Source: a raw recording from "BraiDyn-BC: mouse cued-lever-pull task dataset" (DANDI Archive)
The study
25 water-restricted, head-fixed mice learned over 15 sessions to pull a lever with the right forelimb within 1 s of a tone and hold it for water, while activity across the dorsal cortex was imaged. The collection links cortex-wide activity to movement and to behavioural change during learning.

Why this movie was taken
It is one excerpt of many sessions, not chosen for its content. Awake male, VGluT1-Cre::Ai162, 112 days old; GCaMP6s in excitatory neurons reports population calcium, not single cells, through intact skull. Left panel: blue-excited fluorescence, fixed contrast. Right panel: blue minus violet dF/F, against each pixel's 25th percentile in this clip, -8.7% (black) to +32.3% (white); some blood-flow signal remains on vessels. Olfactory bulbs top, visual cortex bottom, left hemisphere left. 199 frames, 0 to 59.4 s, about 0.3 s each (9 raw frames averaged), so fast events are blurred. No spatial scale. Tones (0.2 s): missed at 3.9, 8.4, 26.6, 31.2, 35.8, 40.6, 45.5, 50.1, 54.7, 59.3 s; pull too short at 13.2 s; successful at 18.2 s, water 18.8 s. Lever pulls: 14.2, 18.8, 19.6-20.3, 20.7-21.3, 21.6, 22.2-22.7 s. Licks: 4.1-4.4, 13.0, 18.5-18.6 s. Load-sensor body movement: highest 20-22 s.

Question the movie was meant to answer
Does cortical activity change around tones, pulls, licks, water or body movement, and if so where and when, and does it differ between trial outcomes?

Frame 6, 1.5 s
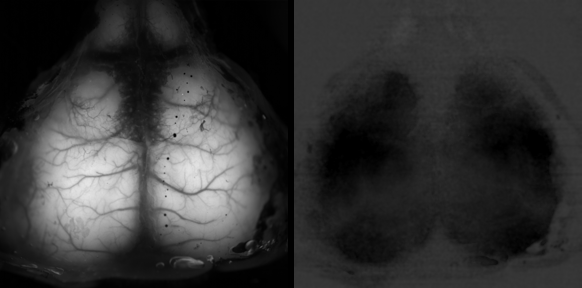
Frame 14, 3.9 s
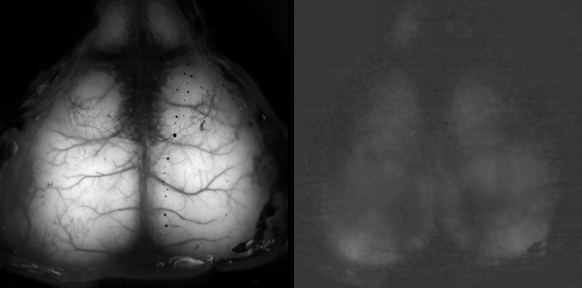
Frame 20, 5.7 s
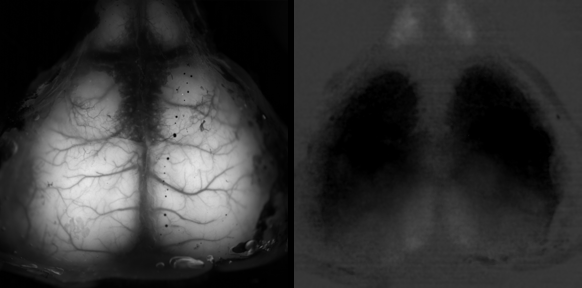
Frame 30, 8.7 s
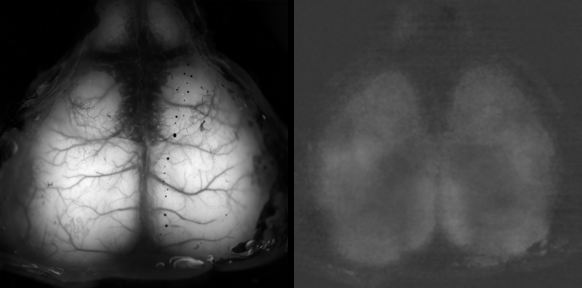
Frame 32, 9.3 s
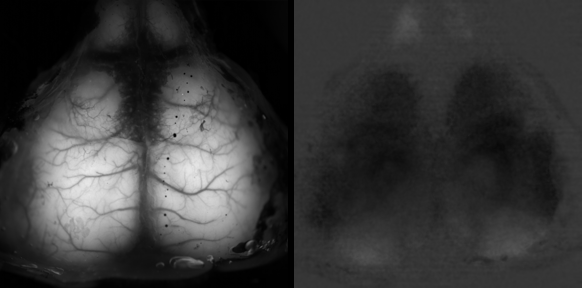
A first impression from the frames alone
The region that falls silent changes: frontal-lateral troughs in the first 27 s, visual troughs from about 34 s. Seen: the deep lows at 1.5, 5.7, 9.9, 15.0 and 23.7 s lie in frontal and lateral somatosensory cortex. Visual cortex is relatively spared in most of them (1.5 s is an exception). The later lows at 34.8, 39.0, 44.1, 52.5 and 57.6 s are sharply bounded in visual cortex on both sides while frontal cortex is raised. Frontal cortex never again falls as deeply. The olfactory bulbs, bright in many early frames, are also mostly dim later. Inference: the cortex may enter a different brain-wide regime after the rewarded, vigorous bout, for example lower arousal, quiet rest or disengagement; every later trial is missed without licks. Slow haemodynamics or drift against the single clip-wide baseline could contribute, but opposite signs in neighbouring areas make uniform drift unlikely. The notes list both trough types but not this change of regime.

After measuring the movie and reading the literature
Frontal lows shrink after correction; visual lows recur
In one minute from one mouse, deep frontal-cortex lows are seen only in the first 25 s after blood-flow correction, but visual-cortex lows occur throughout and frontal dips after ignored tones continue, so a lasting switch of brain state is not shown.

What cannot be settled comes first. Arousal and engagement are untested: no pupil, video or full session is available here, and there is one transition in one movie of one mouse.

In the corrected panel the first reader's contrast is there. Frontal cortex reaches -7 to -8% five times up to 23.4 s and never below -0.5% after 34 s, while all five listed late lows lie in visual cortex with frontal cortex raised. Two parts of the claim fail. Visual lows are not new: seven detrended troughs precede 27 s and seven follow 34 s, although low frames become commoner. And the loss of deep frontal lows depends strongly on subtraction. In blue fluorescence alone frontal cortex falls to -7.2% at 50.7 s, and its mean after 46 s (0.8%) is close to that of the first 12.6 s (1.2%). The implied violet signal falls about 8 points in frontal cortex and 1 in visual cortex, and its map mirrors the apparent frontal rise. This could be proper removal of vasodilation hiding raised calcium, or over-correction. Some contrast survives in blue: frontal activity is raised from about 26 to 46 s, and isolated frontal-low frames are rarer later (10 versus 1).

Beneath the slow level, fast frontal lows continue. After missed tones frontal activity dips in 7 of 9 trials here, five of seven of them late, and in 17 of 19 over three sessions of this mouse, with blue alone giving 18 of 19. V1 troughs come later in the tone interval. So the two trough types are partly phases of a trial. This test was post hoc, gave p=0.30 under rigid shifts, and other mice do not show it (1 of 4 tones).

Movement was the natural alternative, and I narrowed that reading after testing it. Frontal-minus-visual balance falls with recent movement in all three sessions, but mainly because visual cortex rises; blue frontal signal is unrelated to movement. Without the active bout the link in this movie is weak (-0.32; blue 0.09), and late in the clip it is absent. Early still periods also had lower corrected frontal signal than late ones.

The best reading is a slow frontal level change, largely correction-dependent, on which recurring frontal and visual lows ride (about 60%). A true state change remains possible (about 25%). The zero is the clip's own 25th percentile, and a one-minute excerpt can make slow drift look like a switch.

The source passages read do not report this. The nearest opened result is PMC10592480: frontal fluctuations decouple from posterior cortex in quiet rest, in calcium and blood volume. What is left as new is small: one mouse's frontal dip after missed tones, and one contrast whose cause is unknown.

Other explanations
A. True brain-state change (lower arousal, disengagement), about 25%. For: blue frontal is raised at 26.5-46 s; early still bins have lower corrected frontal signal than late ones (-4.9, 1.0, 0.8, 1.4 versus 8.3); no licks later; delayed vasodilation could hide raised calcium in blue, making subtraction right. Against: one transition; no pupil, video or full session; blue frontal mean returns to its starting level after 46 s; blue still bins hardly differ (-3.1, 3.5, 3.4, 3.6 versus 3.1); three of the first four tones were also unrewarded.
B. Wholly haemodynamic or over-correction, about 10%. For: violet maps; the absolute frontal low at 23.4 s is nearly absent in blue (-0.1 within 0.6 s). Against: V1 lows after 46 s persist in blue (-6.9); frontal lows at 5.4, 9.9 and 15.0 s are in blue (-6.0 to -6.4); the 1.8 s low is weaker there (-3.3); even at 23.4 s a detrended blue dip remains (-5.3).
C. Movement or stillness alone, about 5%: see the tests against it above. Day 11 does show frontal-high/V1-low in stillness before movement, and day 3 shows both patterns around movement bouts.
D. Bleaching, LED drift or splice, <3%: violet falls regionally; no repeated frames.
E. Reward as cause: untestable with one reward; day 3 shows both patterns with no reward in the clip.

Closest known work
PMC10592480 (opened), nearest: calcium and blood volume in awake mice; sustained quiet rest brings large anterior-lateral frontal fluctuations decorrelated from posterior cortex, with smaller pupil, in both signals. Differs: locomotion rather than a tone task, correlation maps rather than troughs. Left as new here: only one mouse's frontal dip after missed tones and this one early-late contrast.
PMC5883328 (opened): arousal affects cortical areas differently, even with opposite signs; voltage imaging, running.
PMC8186564 (opened): motor areas rise in anticipation of trial onset in trained mice; visual task; resembles the pre-tone frontal rise.
PMC8285666 (opened): cue-evoked orofacial suppression, but after whisker stimuli in expert hit trials.
PMC12119086 (opened): activity-independent GFP changes comparable to sensor signals; isosbestic correction hard to implement accurately.
PMC7758730 (abstract only): engagement suppresses low-frequency fluctuations globally.

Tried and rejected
Needed but not runnable: pupil, full session, all animals, the violet channel itself (only inferred by subtracting the two panels). An imitation of the authors' regression gave a frontal slope near zero (-0.12) and a frontal minimum of -9.9 after 46 s, but its values at the end of the clip are filter-edge artefacts (V1 -30), so it is not used as evidence. Movement as the full cause: failed after excluding 12-28 s, within 34-60 s, and for blue frontal. Rolling baselines of 15-30 s: corrected frontal minima -4.3 to -5.3 (34-46 s) and -5.0 to -6.3 (46-59 s) against -4.5 to -5.7 early. Strict separation of trough types: rejected. Violet as a leaky integral of blue frontal: best r -0.60, suggestive only. Rigid-shift tone test not significant here. Generality to other mice: unsupported; in #73 movement correlates with corrected frontal in the opposite sense (0.54).
Averaging and excerpting: 0.3 s averaging cannot make multi-second lows. The 25th-percentile clip baseline sets the zero, so "silent" means low relative to this minute. The 60 s excerpt could make an ordinary slow fluctuation look like a switch. The 1:1 subtraction did produce most of the late raised frontal floor.

